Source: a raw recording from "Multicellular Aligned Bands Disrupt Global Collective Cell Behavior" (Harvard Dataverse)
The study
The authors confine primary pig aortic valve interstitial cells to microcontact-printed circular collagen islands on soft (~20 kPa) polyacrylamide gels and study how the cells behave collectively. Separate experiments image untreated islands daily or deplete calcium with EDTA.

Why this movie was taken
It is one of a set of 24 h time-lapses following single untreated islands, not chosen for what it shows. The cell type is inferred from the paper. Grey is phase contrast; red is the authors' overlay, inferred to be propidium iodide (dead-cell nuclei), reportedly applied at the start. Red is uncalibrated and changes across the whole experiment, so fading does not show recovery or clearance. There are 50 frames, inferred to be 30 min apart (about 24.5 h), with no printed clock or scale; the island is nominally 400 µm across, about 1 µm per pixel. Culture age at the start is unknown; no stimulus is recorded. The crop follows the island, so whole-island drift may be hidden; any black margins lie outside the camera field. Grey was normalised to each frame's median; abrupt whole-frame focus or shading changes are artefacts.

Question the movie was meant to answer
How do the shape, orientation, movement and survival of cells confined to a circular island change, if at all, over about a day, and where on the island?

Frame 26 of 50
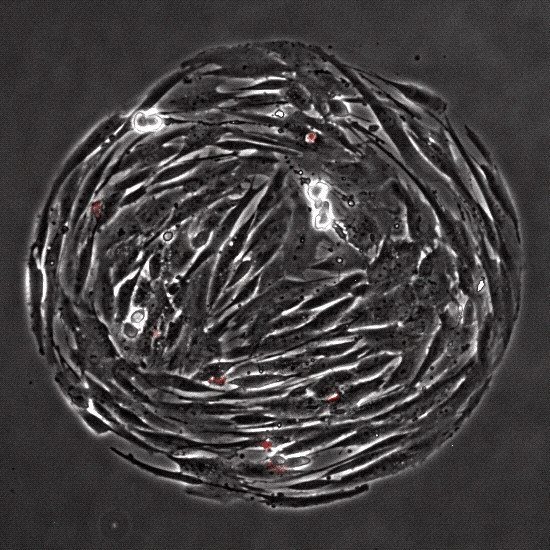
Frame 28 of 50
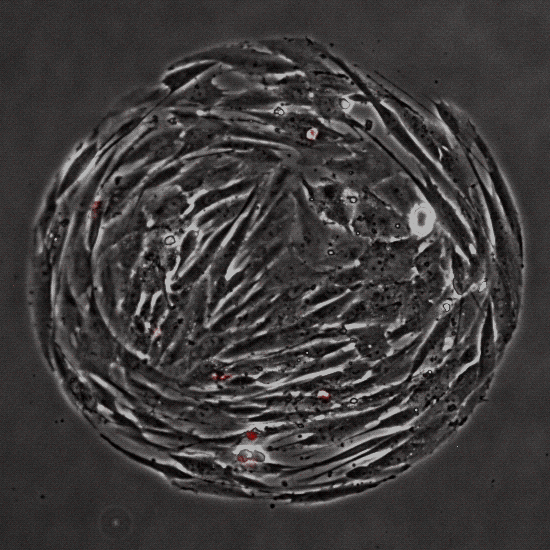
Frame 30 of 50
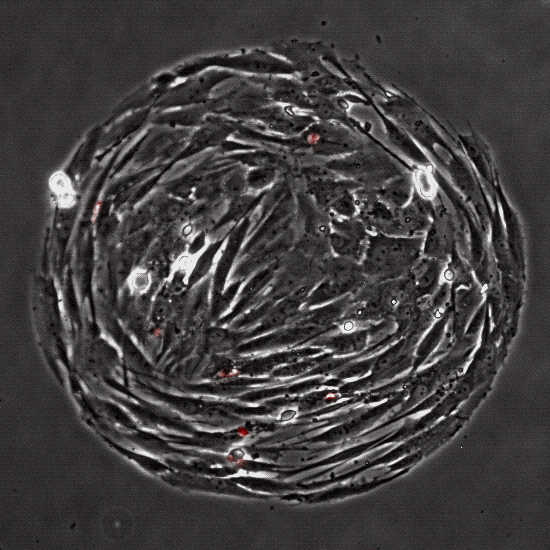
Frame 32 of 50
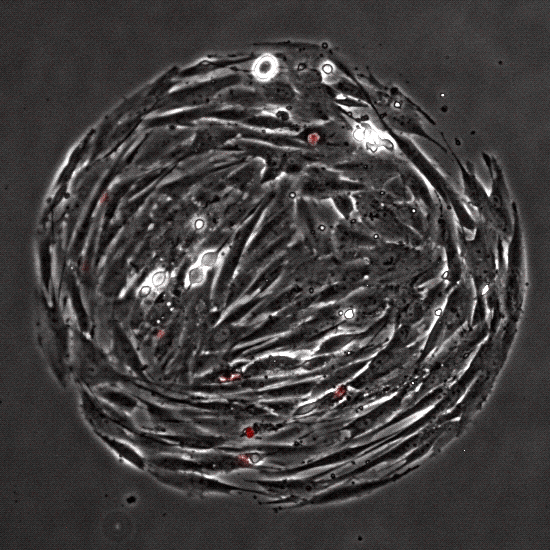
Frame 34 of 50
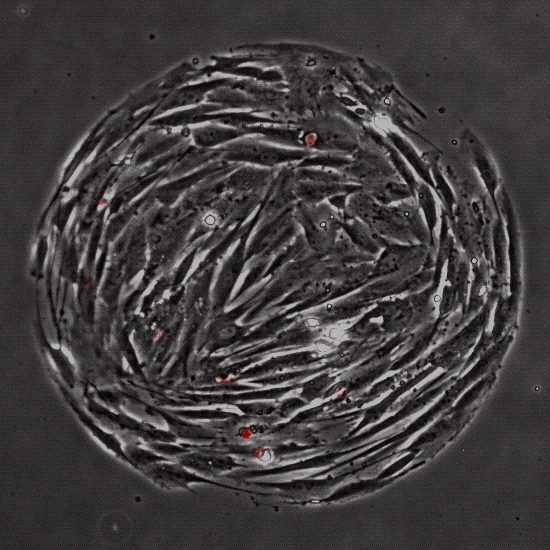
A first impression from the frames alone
Opposite orientation defects cancel and the interior settles into one diagonal array with two sharp turns. Seen: conflicting bundles and a wedge of broad cells above the centre give way to near-parallel diagonal spindles, with a defect pair lost around frames 36-37. The notes put interior order at about 0.5 until roughly 14 h and about 0.8 at the end. Established: models of spindle cells in a disc relax to two defects (PMC8767198). Unexplained: the notes say two other untreated islands showed no comparable rise, so something specific to this island (culture age, density, starting defect layout) may permit it.

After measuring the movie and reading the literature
Valve cells lose a misaligned patch and align
On one of four circular islands of pig heart-valve cells, a lasting spot where cell bundles clashed disappeared about 16 to 18 hours into the film and the interior became one diagonal array with a sharp turn near each end, much as known theory predicts for elongated cells in a disc.

What could not be tested comes first. No force, cell count or culture age is available, there is one lost pair in one of four islands, and the source paper could not be opened.

Spindle-shaped valve cells lie along the edge of this island throughout (rim alignment 0.90-0.97). That boundary requires the equivalent of two comet-shaped faults (+1/2 defects) inside. For most of the first 16-18 h the island also carried an extra opposite pair: a third comet where two bundles meet in a chevron above the centre, and a three-armed fault (-1/2) below it, beside a wedge of broad cells.

The observation holds. The pair goes at every smoothing scale, between frames 32 and 37 depending on scale, with brief new pairs only at the finest scale. The comet moved about 55 px toward an almost stationary partner. Interior order rose from 0.55 at frame 26 to 0.86 at frame 50, all in sharp frames, without a jump at the focus change and almost unaffected by blur. The mean axis hardly changed, so misaligned cells were absorbed; the interior did not turn. The pair was not new at frame 26: it dates from the start, with a near-loss at frames 2-3 in defocused images.

Is this island special? Other islands have extra faults too, but for at most 11 consecutive frames against 36 here. One, 8-2, rises to 0.80 and falls back. A field calculated only from the fault positions follows the order in this island (r 0.94), less well in two others (0.73, 0.57) and not in 12-1 (-0.02); the check is partly circular. Starting layout therefore accounts for much of this island's rise, not for every difference between islands.

A published calculation begins with the same four faults in a disc and ends with two (PMC8767198), and pair loss is recorded in myoblast sheets (PMC10019763). What is left as new is a timed live example in valve cells on soft gel. The last positions, 0.66 and 0.75 R, fit the expected rest state, but the right-hand fault was nearer the centre in most earlier frames.

Two mechanisms stay open. Tail-first motion fits contractile cells, yet attraction predicts the same direction and no local jet was found. A cell across the gap divided at frames 24-26, but three earlier roundings near the pair led to no loss, so division as the trigger is unlikely.

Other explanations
1. Contractile self-propulsion of the +1/2. Needed test, came out against or uninformative: local displacement near the pair in frames 30-34 was about 1 px per frame with no tailward jet (known-shift control exact, but cell turnover weakens it). For: it moved broadly tail-first (tail at -69 to -114 degrees in frames 26-36 at sigma 16; net move down and right), about 11 px/h, roughly 9 um/h if 0.8 um/px. But the -1/2 lay on the tail side, so passive attraction predicts the same. n = 1 defect. 0.3 as a contributor.
2. Division of a bridging cell released the pair. Needed test, run, against: of 4 roundings within 70 px of the pair in frames 1-36 (one at frames 11-12, two at 15-16, one at 24-26) only the last was followed by loss, and about 3 h passed before closure began. Bridging position was judged by eye. 0.07.
3. Focus or smoothing artefact: no S jump at frame 26, little effect of blur, loss at all scales with exceptions only at sigma 12. Under 0.03.
4. Rising density: interior bright-spot count flat in sharp frames (232-258), a weak proxy; cells were not counted. 0.15 as a contributor.

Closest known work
Nearest, PMC8767198 (opened): computed spindle-cell alignment in a disc; three +1/2 and one -1/2 lose a pair, then two +1/2 settle. Same charges, order of events and end state; it is a numerical minimisation, without living valve cells or real time. It summarises Duclos et al. 2017 (spindle cells in discs end with two +1/2; not opened). Left as new: one live example in valve cells on soft gel, with the pair's duration and closing time.
PMC10019763 (opened): C2C12 sheets, +1/2 move tail-first and annihilate with -1/2; annihilating ones about 20 um/h, stationary under 10 um/h. Same event; myoblasts, unconfined. Our roughly 9 um/h is in its stationary range.
PMC12518141 (opened): endothelium under flow, long-lived bound pairs that later annihilate; reports proliferation uncorrelated with defect position.
PMC8478414 (opened): fibroblasts on discs, circumferential rim alignment; no annihilation passage found.
PMC10372565 (opened): fibroblast division and imposed +1/-1 defects; no division-triggered annihilation in the passages read.

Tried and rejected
Focus explanation for the order rise: rejected. Smoothing artefact: rejected for the loss, kept for its exact time. Crop drift: about 5 px, too small. Contractile jet: none clear. Division as trigger: 1 of 4 nearby roundings followed by loss, lowered. Defect layout alone as the explanation of every island's order: narrowed, fails in 12-1. Density proxy: flat, weak. A check printed nothing and was repeated as a check. Excerpting: all 50 consecutive frames were analysed; averaging enters through the smoothing, and the fixed crop follows the island, so only whole-island motion could be hidden.

